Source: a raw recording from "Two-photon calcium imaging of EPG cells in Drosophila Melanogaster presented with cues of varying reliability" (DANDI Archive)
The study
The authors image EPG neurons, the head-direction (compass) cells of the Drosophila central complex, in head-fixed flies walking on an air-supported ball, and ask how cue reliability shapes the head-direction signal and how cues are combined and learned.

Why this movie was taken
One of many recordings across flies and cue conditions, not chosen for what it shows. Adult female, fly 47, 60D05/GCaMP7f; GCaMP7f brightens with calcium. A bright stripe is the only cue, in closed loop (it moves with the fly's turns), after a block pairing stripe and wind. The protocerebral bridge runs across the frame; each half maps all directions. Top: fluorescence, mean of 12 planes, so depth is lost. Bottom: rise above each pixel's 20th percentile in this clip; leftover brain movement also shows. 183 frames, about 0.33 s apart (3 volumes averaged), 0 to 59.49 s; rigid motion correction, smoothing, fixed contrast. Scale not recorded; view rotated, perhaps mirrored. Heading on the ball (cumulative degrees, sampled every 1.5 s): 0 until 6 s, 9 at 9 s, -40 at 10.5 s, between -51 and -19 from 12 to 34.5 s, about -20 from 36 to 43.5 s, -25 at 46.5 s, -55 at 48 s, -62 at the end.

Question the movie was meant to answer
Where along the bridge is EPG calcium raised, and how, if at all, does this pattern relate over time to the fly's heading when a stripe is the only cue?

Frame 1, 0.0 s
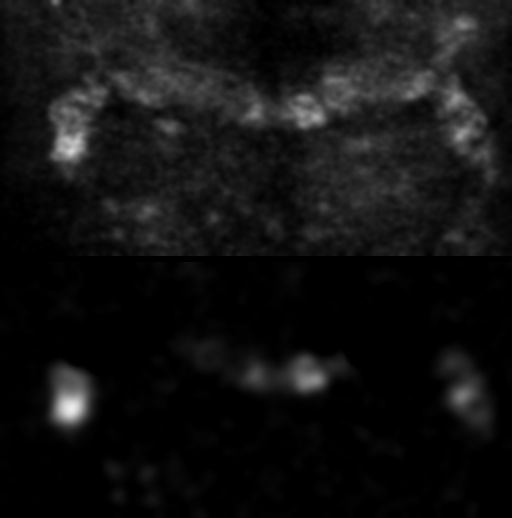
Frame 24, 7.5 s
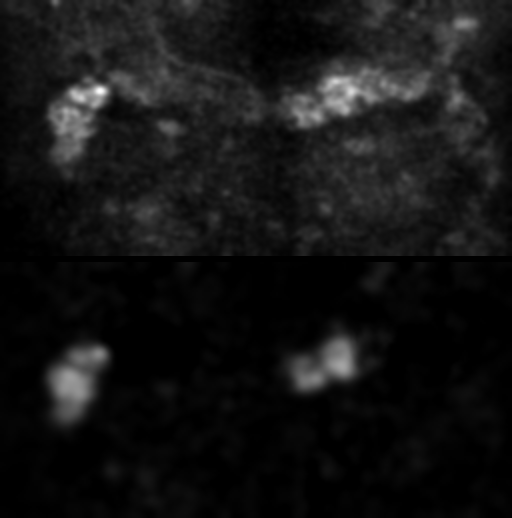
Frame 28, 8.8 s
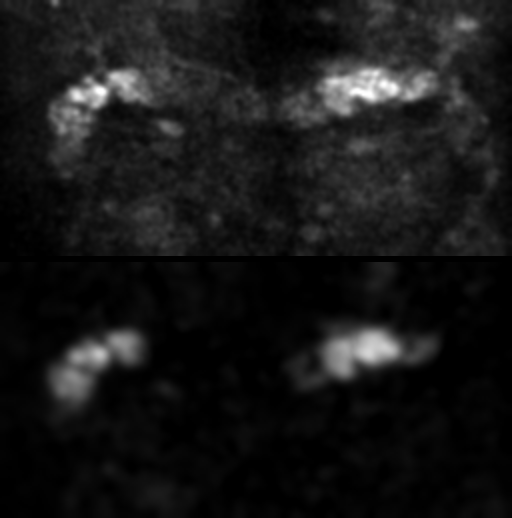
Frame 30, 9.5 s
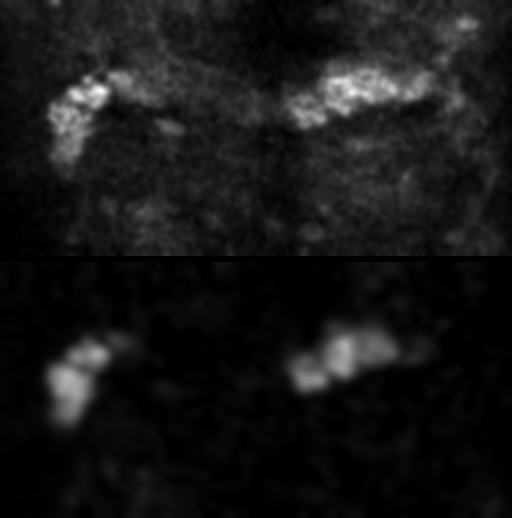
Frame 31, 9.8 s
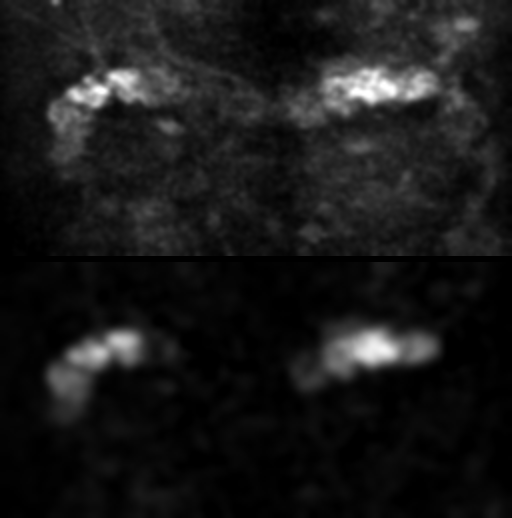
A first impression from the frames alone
The compass seems to use two offsets: near the map's seam when dim and steady, about two glomeruli further on when bright. In the frames, the EPG bump sits near the seam at 0-6 s and 36-43 s, when sampled heading is flat at 0 and about -20 degrees. In most other periods it lies clearly further along both halves. Heading near -20 to -30 degrees occurs with both placements: the bump is near the seam at 36-43 s but well advanced at 21 and 27 s. According to my notes the whole-clip gain is about 2.5, while other clips are near one. Switching between two offsets of 80 to 100 degrees would explain this better than a uniformly high gain. Each change of offset accompanies brightening or dimming and partly precedes the sampled turn. Inference: when the fly is quiet, the stripe may lose its hold, or the pairing block may have left two competing stripe-to-compass mappings. One clip with two quiet periods cannot establish bistability.

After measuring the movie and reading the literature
Fly compass slides while recorded heading stays flat
In one one-minute recording from one fly, the compass signal slid by up to about 95 degrees relative to the recorded heading and back, including in three of four stretches when the sampled heading was flat, which fits a loosely held compass or missed ball motion better than a switch between a dim and a bright setting.

The tests that would settle this, full-rate heading and walking speed over the whole block, could not be run: the record gives heading only every 1.5 s, and walking speed not at all. What follows is one movie of one fly.

Each half of the bridge carries one bump. I divided each half into eight glomeruli; the halves agree with a fixed 20-degree difference, so noise in one half is not the cause, though both share the same focus.

The first reader was right that the bump keeps no fixed relation to sampled heading. Offset is low at 0-7.5 and 33-43.5 s and high at most other times, and similar headings occur with both. Two offsets with unit gain fit twice as well as one steep line. The separation is about 60 degrees, not 80-100.

The rest of the claim fails. The low state is not steady: in three of four stretches of flat heading the bump slides at 3-6 deg/s in both halves, in differing directions. The first rise builds gradually over nine seconds, before the first large turn. Dimness does not label the low offset: at 49-53 s heading is flat and the bump dim, yet the offset is high; about 32-33 s the seam position is bright.

Several measurements go against my own reading of a loosely held bump. The fourth flat stretch shows no slide. Only two of five large heading steps moved the bump about one for one, and local gain at 10-30 s is near zero. The offsets are more clustered than 96% of matched random walks, although this was tested after the fact on three transitions, and by coarse phase other movies are as clustered. Spots and background texture differ somewhat in the low-offset flat stretches, so a small focal change is possible. In the same fly with wind, neither flat stretch had a fast slide. The other movies have more consistent offsets (vector strength 0.81-0.94 against 0.51), so nothing here generalises to other flies.

Could processing make it? Averaging three volumes (0.33 s) cannot make slides lasting seconds. Averaging twelve planes could hide a depth change. The excerpt is about 60 s, picked for turning. Sparse heading hides brief turns but not a net change in cumulative heading; slip or a tracking fault could produce the mismatch.

I favour, at about one half, a bump loosely held by the stripe; its cause is untested. Nearest in print is the low-frequency shift of E-PG phase against heading in darkness, and amplitude varying with turning (PMC5440168). What is left as new is only that such slides appear here with a bright stripe on.

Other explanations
1. Missed or faulty heading: sparse sampling, ball slip, tracking fault (p about 0.2). FOR: heading is exactly flat during slides; sub-second bump excursions at 30-33 and 44-47 s; 3 of 5 large steps not followed 1:1. AGAINST: turns between samples are still included in the cumulative heading, so sampling alone cannot give two placements at one heading; slip or tracking error is needed.
2. Two stored stripe-to-compass mappings, bistable offset (p about 0.1). FOR: two-offset fit, more clustered than 96% of random walks, return to near both values. AGAINST: graded slides, drift inside the low state, three transitions, clustering no greater than in other movies by coarse phase. The version 'dim and steady = low, bright = high' is contradicted by 49-53 s. No link to wind or pairing is testable here.
3. Stripe poorly visible at some headings (p about 0.08). FOR: PMC9729112 drops times when the cue is behind the fly. AGAINST: the same heading gives both offsets.
4. Focus or depth change (p about 0.05). FOR: lower-left spots and background differ in the low-offset flat epochs. AGAINST: slide in both halves at matching rates; 49-53 s is flat without the spot change.
5. Uniform high gain (p about 0.04). AGAINST: twice the residual.

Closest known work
Nearest: PMC5440168 (opened, passages): E-PG phase tracks heading in darkness with some drift and larger low-frequency shifts, and bump amplitude varies with angular velocity. Same: offset shifts and brightness that follows turning. Left as new: only that slides of 3-6 deg/s occur with a bright stripe on and sampled heading flat, in one clip of one fly.
PMC12321575 (opened, passages): same dataset; variable accuracy and offset remapping between blocks; no within-block slide described in what I read.
PMC12724720 (opened, passages): offset variable in darkness, stable with a cue, remapped in a small subset of flies; tracking poor with a cue when octopamine is disrupted.
PMC9729112 (opened, passages): slow representational drift over long intervals even in controls; offset otherwise stable.
PMC5328262 (opened, passages): model paper; offset persists for minutes, can shift between experiments.
PMC4704792, PMC7753972, PMC7115876: tried, not in the open collection, not read.

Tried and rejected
Single high gain (twice the residual). Dim/bright as label of the offsets (contradicted at 49-53 s and about 32 s). Local gain within 10-30 s: near zero; may be aliasing by 1.5 s sampling, but it does not support unit gain. Equal-arc phase normalised within the clip inflated this movie's range, so glomerular calibration was used. Focus artefact: unlikely, not excluded. Pixel clipping at the bright end of the fixed contrast was not tested. Absolute offsets cannot be compared between stripe and wind clips, since heading is zeroed at each clip start. My first draft said static spots changed by under 10% and that no other movie shows offsets tied to brightness; the spots change by 10-18% and the second was not formally tested, so both are corrected.

